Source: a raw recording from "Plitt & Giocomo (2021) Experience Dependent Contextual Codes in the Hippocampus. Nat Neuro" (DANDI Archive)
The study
Head-fixed mice ran along virtual-reality linear tracks whose appearance could be blended between two extremes (morph 0 and 1), while neurons in hippocampal area CA1 were imaged by two-photon microscopy through an implanted cannula. 'Rare morph' mice trained largely on the extremes; 'frequent morph' mice saw all morphs equally often. The study asks how prior experience shapes the way CA1 represents position and context.

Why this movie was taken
It is one recording of that collection, not chosen for its content. Awake male mouse R2, rare morph group, CaMKII-cre hemizygous; CA1 pyramidal cell layer. Excitatory neurons express GCaMP6f (AAV-PHP.eB, retro-orbital), which brightens as calcium rises when a neuron fires. Left: fluorescence. Right: same field, rise above each pixel's median in this clip divided by local noise; active cells are bright spots, fine speckle is noise. A cell bright for most of the clip may not show there. No aligned behaviour record, so position, running, licking, reward and morph are unknown. The clip covers 0 to 3.105 s in 13 frames, about 0.26 s apart, nearly the whole 55-frame recording (15.46 frames/s). Four raw frames averaged per frame, pixels binned 2x2, frames aligned, neighbouring frames smoothed, so brief events are blurred in time. Scale not recorded; orientation may be rotated or mirrored.

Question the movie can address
Which cells, if any, change in brightness during these few seconds, where in the field, and when?

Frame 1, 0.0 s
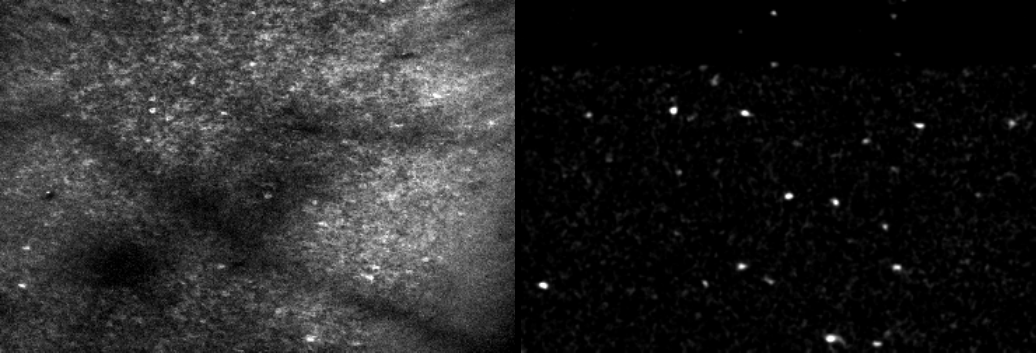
CA1 pyramidal neurons form a thin, densely packed sheet, and here two-photon imaging cuts through hundreds of their GCaMP6f-filled cell bodies, giving the grainy texture. The branching dark bands are probably vessel shadows or places where the curved layer leaves the focal plane; they recur in another recording of this mouse and field. The round dark patch does not, so it probably lies in the optical path rather than in the tissue. Each pyramidal cell integrates input from CA3 and entorhinal cortex while local inhibition, unlabelled here, keeps most cells quiet. When a cell fires, especially in a burst, voltage-gated channels admit calcium; GCaMP6f brightens within roughly a tenth of a second and fades over several tenths or longer. In other work, many of these cells fire at particular places, and the study asks how experience with morphed tracks shapes that code. This clip can show only who is active and when.

As it opens, activity is already sparse and distributed: around ten cells stand well above their own median, with fainter ones between them. They are scattered across the sheet rather than clustered, as expected where neighbouring CA1 cells often have unrelated place fields (PMC12933062). Their calcium may be rising or already decaying from earlier spikes; one frame cannot tell. The strip along one edge is dimmer at the very start of the recording, which hides rises there; it does not show silent neurons.

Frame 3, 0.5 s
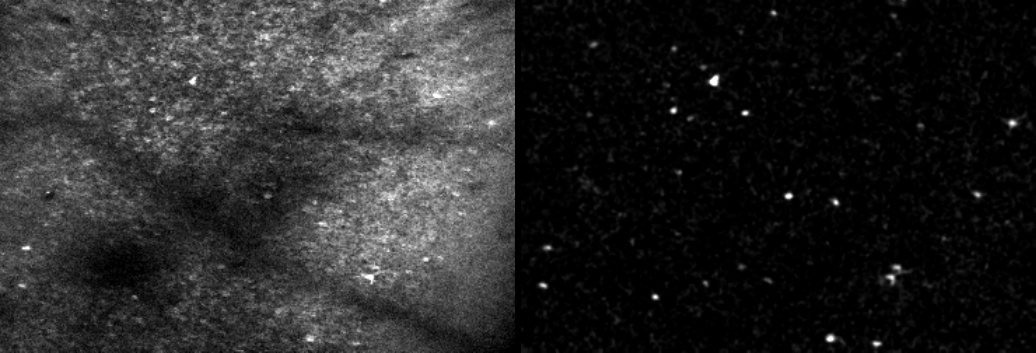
The active set of pyramidal cells is turning over: some cells begin new calcium transients while others clear calcium from earlier firing. The strongest rise is in a neuron in the upper part of the sheet. It already carried a moderate signal at 0.0 s, gained a little by 0.3 s and then became the brightest cell by 0.5 s, as a burst added to earlier firing would do. Weaker rises appear in scattered cells near both sides and lower in the field. In the lower right, one cell fades slightly as its close neighbour brightens.

Meanwhile, a cell in the upper right and one in the lower middle drop almost to their own medians; in raw fluorescence each has lost roughly half its brightness, so some calcium remains. Several others dim more slowly, consistent with calcium extrusion and GCaMP6f unbinding after spiking stops. A few persist, so they probably fired longer or again. This could be place-cell turnover along the track or a rest-related event.

The edge strip, dim at the very start, has recovered its raw brightness, so early activity there was hidden rather than absent.

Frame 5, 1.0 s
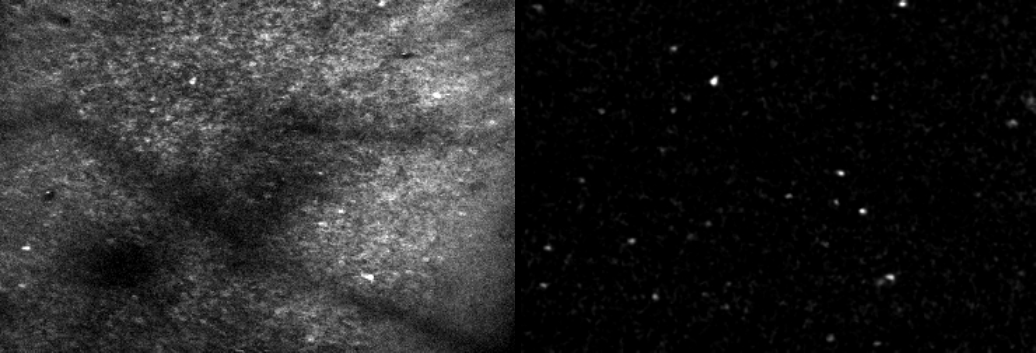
Most of the pyramidal cells active at 0.5 s have probably stopped firing and are clearing calcium, while a smaller new group takes over. Fewer cells now stand out even in raw fluorescence, so early activity is subsiding faster than new transients replace it. The cell in the centre of the sheet, the one near the right edge and the pair at the bottom fade over about half a second, as expected for GCaMP6f once spiking stops. One lower-left cell holds until 0.8 s and then drops, so it probably fired longer. The strong upper cell also stays high to 0.8 s and is only starting to decline. In the lower-right pair, one neighbour fades first while the other stays bright until 0.8 s, so they seem to be driven independently.

Two cells right of centre appear faintly at 0.8 s and brighten by 1.0 s, and another does so at the top edge. These later onsets, in different cells, suggest staggered recruitment rather than one population burst. That fits place-cell turnover but does not exclude successive rest-related events, since smoothing hides finer timing.

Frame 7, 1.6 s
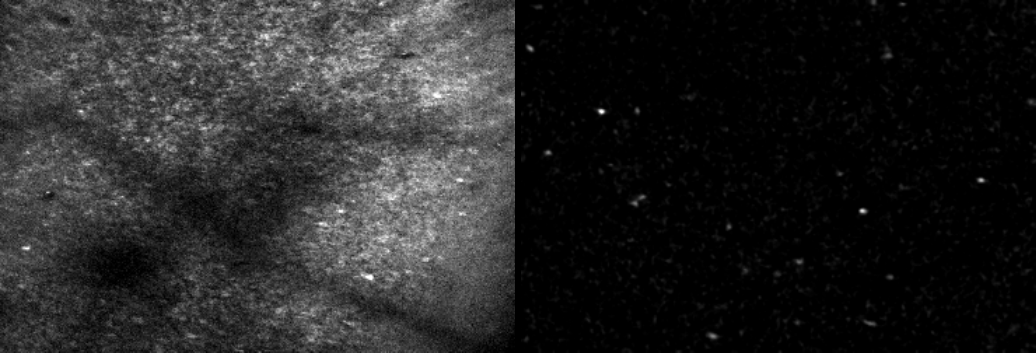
The pyramidal layer is handing activity to yet another small set of cells. The strong upper neuron, bright since 0.5 s, dims sharply by 1.3 s and is back at its own median by 1.6 s, having lost almost two thirds of its raw contrast since 0.8 s. This steady decay suggests its spiking had ended, leaving calcium extrusion and GCaMP6f unbinding to finish the transient. The top-edge cell also fades. Of the two later-onset cells right of centre, one fades while the other stays bright throughout, probably through further spikes.

Meanwhile, an upper-left neuron, faint at 1.0 s, rises strongly by 1.3 s and stays high. A cell near the right side starts more slowly, weak at 1.3 s and clearer at 1.6 s. A few weaker cells appear on the left and at the bottom.

The lower-right cell nears its median yet has lost only about a seventh of its raw contrast since 0.8 s. It is far dimmer in another recording of this field, so its brightness here is more likely prolonged calcium elevation, which raises its median, than strong GCaMP expression. These scattered, unsynchronised onsets strengthen the case for staggered recruitment, but not specifically for place coding.

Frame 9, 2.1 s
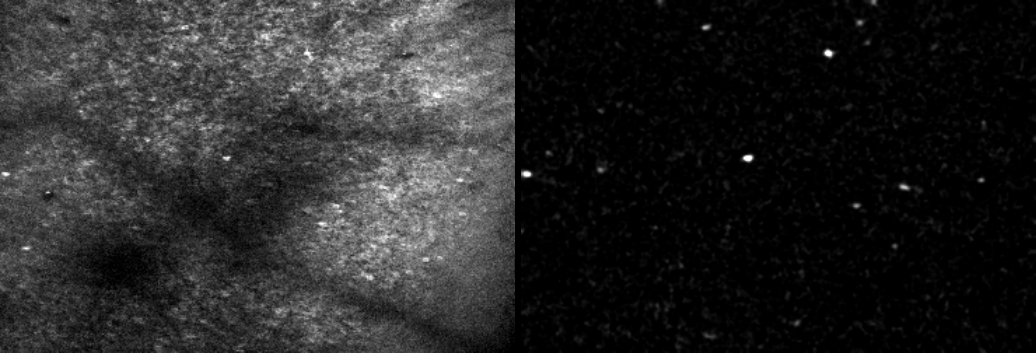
A new group of pyramidal cells is recruited, and this time three strong onsets nearly coincide. A neuron in the upper sheet, one beside the central dark band and one at the left edge are near baseline at 1.6 s, visible by 1.8 s and the brightest by 2.1 s, consistent with burst-driven calcium entry. Frame smoothing may make their start look early and could hide their firing order. A cell toward the right also appears by 1.8 s but then holds. Shared input or overlapping place fields could align these distant cells, as could a rest-related event or chance.

The upper-left neuron fades toward its own median, though its raw fluorescence stays well above where it began, so it is still clearing calcium. Right of centre, the persistent cell fades as its immediate neighbour brightens, so adjacent cells again seem to be driven separately.

The lower-right cell now dims faster, losing about a third of its raw contrast since 1.6 s, as expected once the firing behind its prolonged calcium elevation slows or stops.

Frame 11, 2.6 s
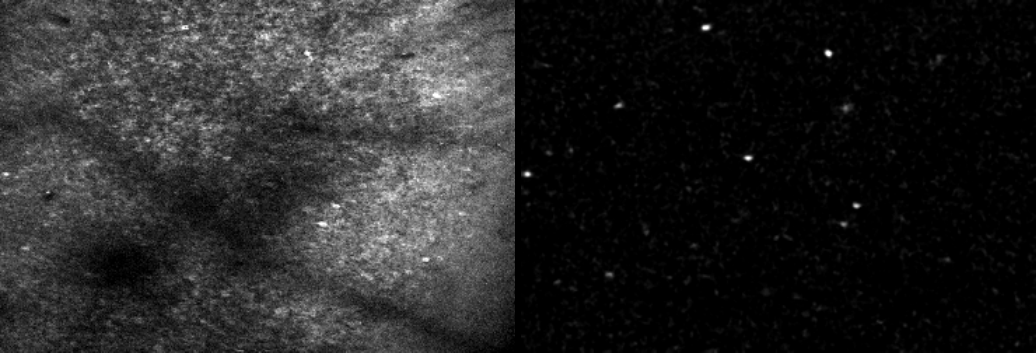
The three pyramidal cells that rose together by 2.1 s now diverge. All stay high through 2.3 s, but by 2.6 s the cell beside the central dark band has dimmed most and the left-edge cell has weakened, while the upper one is still bright. Their spiking probably tapered off at different times, so their near-shared onset need not mean a shared drive throughout.

Recruitment continues around them. A cell near the top edge, moderate at 2.1 s, is among the brightest by 2.3 s and holds. Right of centre, one cell peaks at 2.3 s and starts to decline as its neighbour, already bright in raw fluorescence, rises further. Weaker cells appear on the left, and a faint, broad rise in the upper right may be an out-of-focus soma or neuropil.

Two right-side cells have returned to baseline. A lower-left cell dims only in raw fluorescence, probably because prolonged calcium elevation had raised its median.

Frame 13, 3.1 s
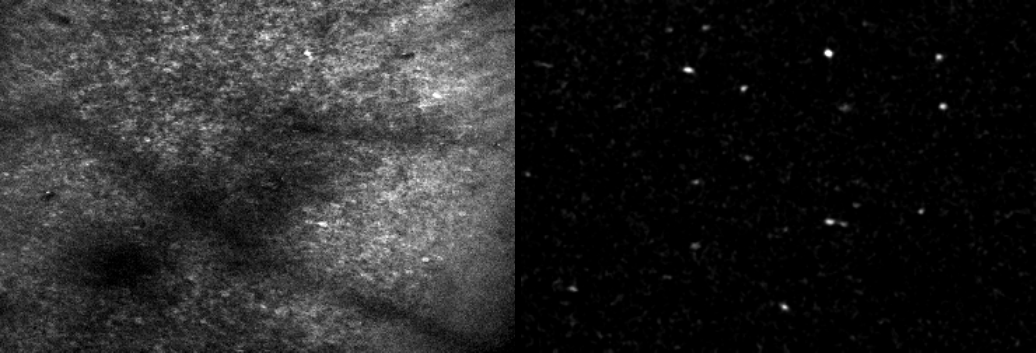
The pyramidal layer again exchanges part of its active set, as it did between 1.3 and 1.8 s. Four bright neurons are much weaker by 2.8 s, but not in one step: the cell beside the dark band had lost most of its signal by 2.6 s, while the left-edge cell, the top-edge cell and one right of centre fall mainly between 2.6 and 2.8 s. In raw fluorescence the last two then hold at about half their peak, so their firing probably slowed rather than ended, although smoothing flattens the last frame.

New transients build over the same interval in two upper neurons, two near the upper-right side and one at the bottom. One of the upper-right pair had begun by 2.6 s and then holds, while the others grow further by 3.1 s, one of the upper pair most.

The upper neuron of the earlier trio stays bright, as it has since 2.1 s; it dipped slightly at 2.6 s and recovered, which suggests repeated firing. Right of centre, another neighbour lights up while the adjacent bright cell fades slightly.

The falls and rises could reflect a change in shared input, but unrelated transients would overlap this much by chance. The texture of inactive tissue shows no shift or loss of focus, so these are changes in the cells. Throughout, activity stays sparse and scattered; without behaviour, neither place coding nor rest-related firing can be assigned.

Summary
CA1 pyramidal neurons sum excitatory input under strong local inhibition, so few fire at once. Spikes admit calcium, GCaMP6f brightens quickly, and the signal fades as calcium is cleared.

Here, small scattered groups took turns while overall activity subsided. About ten cells stood out at 0.0 s, and most faded by 1.0 s. A strong upper neuron, already moderately bright, rose further by 0.5 s, held to 0.8 s, then decayed through its median by 1.6 s. Cells right of centre appeared around 0.8-1.0 s, and an upper-left neuron rose by 1.3 s. Three distant neurons rose nearly together by 2.1 s, then diverged. By 2.8 s four bright cells had dropped, at slightly different times, while several others rose; most of these strengthened by 3.1 s. One upper neuron stayed high from about 2.1 s to the end. Sites standing clearly above the local texture in raw fluorescence fell from about 36 to 20, while inactive tissue dimmed only about 2%, so bleaching does not explain the decline.

Most of the sheet never stood out. Bursts probably drove the strong rises, but spikes were not recorded.

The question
The movie answers this partly. Individual cells clearly change at identifiable places and times: scattered cells at 0.0 s, the upper neuron by 0.5 s, right-of-centre cells by 1.0 s, upper-left and right-side cells by 1.6 s, a widely spaced trio by 2.1 s, and mostly upper and right-side cells plus one near the bottom by 3.1 s. The active cells are spaced no closer than random placement would give, and no travelling wave is apparent.

Exact onsets, firing order and spike counts are blurred by averaging and smoothing. A return to the clip median is not a return to rest: several cells were still losing calcium below that point. Cells active throughout may be missed, an edge strip was dim for the first 0.3 s, and the faintest spots are uncertain. Without behaviour, these frames cannot say whether place, context, reward or rest drove the activity.

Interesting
1. Several cells fell as others rose between 2.6 and 2.8 s. A switch in shared input or inhibition could do this, but so much overlap is expected by chance from independent transients, and a similar exchange occurred at 1.6-1.8 s. Confidence in a shared switch is low; a focal shift is unlikely, because inactive tissue kept its texture and position. Test it with unaveraged frames and longer recordings with behaviour.

2. Close neighbours right of centre brightened at different times (1.0-3.1 s), as did the lower-right pair earlier. They may receive separate input, as in other work where nearest neighbours share place fields no more than distant cells do (PMC12933062). Close pairs were on average neither clearly correlated nor anticorrelated here, so competition through local inhibition remains a guess. Segment the cells, subtract neuropil and test pairwise correlations against distance over many laps.

3. Some cells stayed bright for long periods in raw fluorescence. The upper-right cell was bright throughout and equally steady for 45 s in another recording of this field, so it probably expresses more GCaMP6f or is unhealthy. The lower-right cell, bright until about 1.6 s before dimming, is much dimmer in that recording, so it probably had prolonged calcium elevation here. Check nuclear filling and a calcium-insensitive co-label.

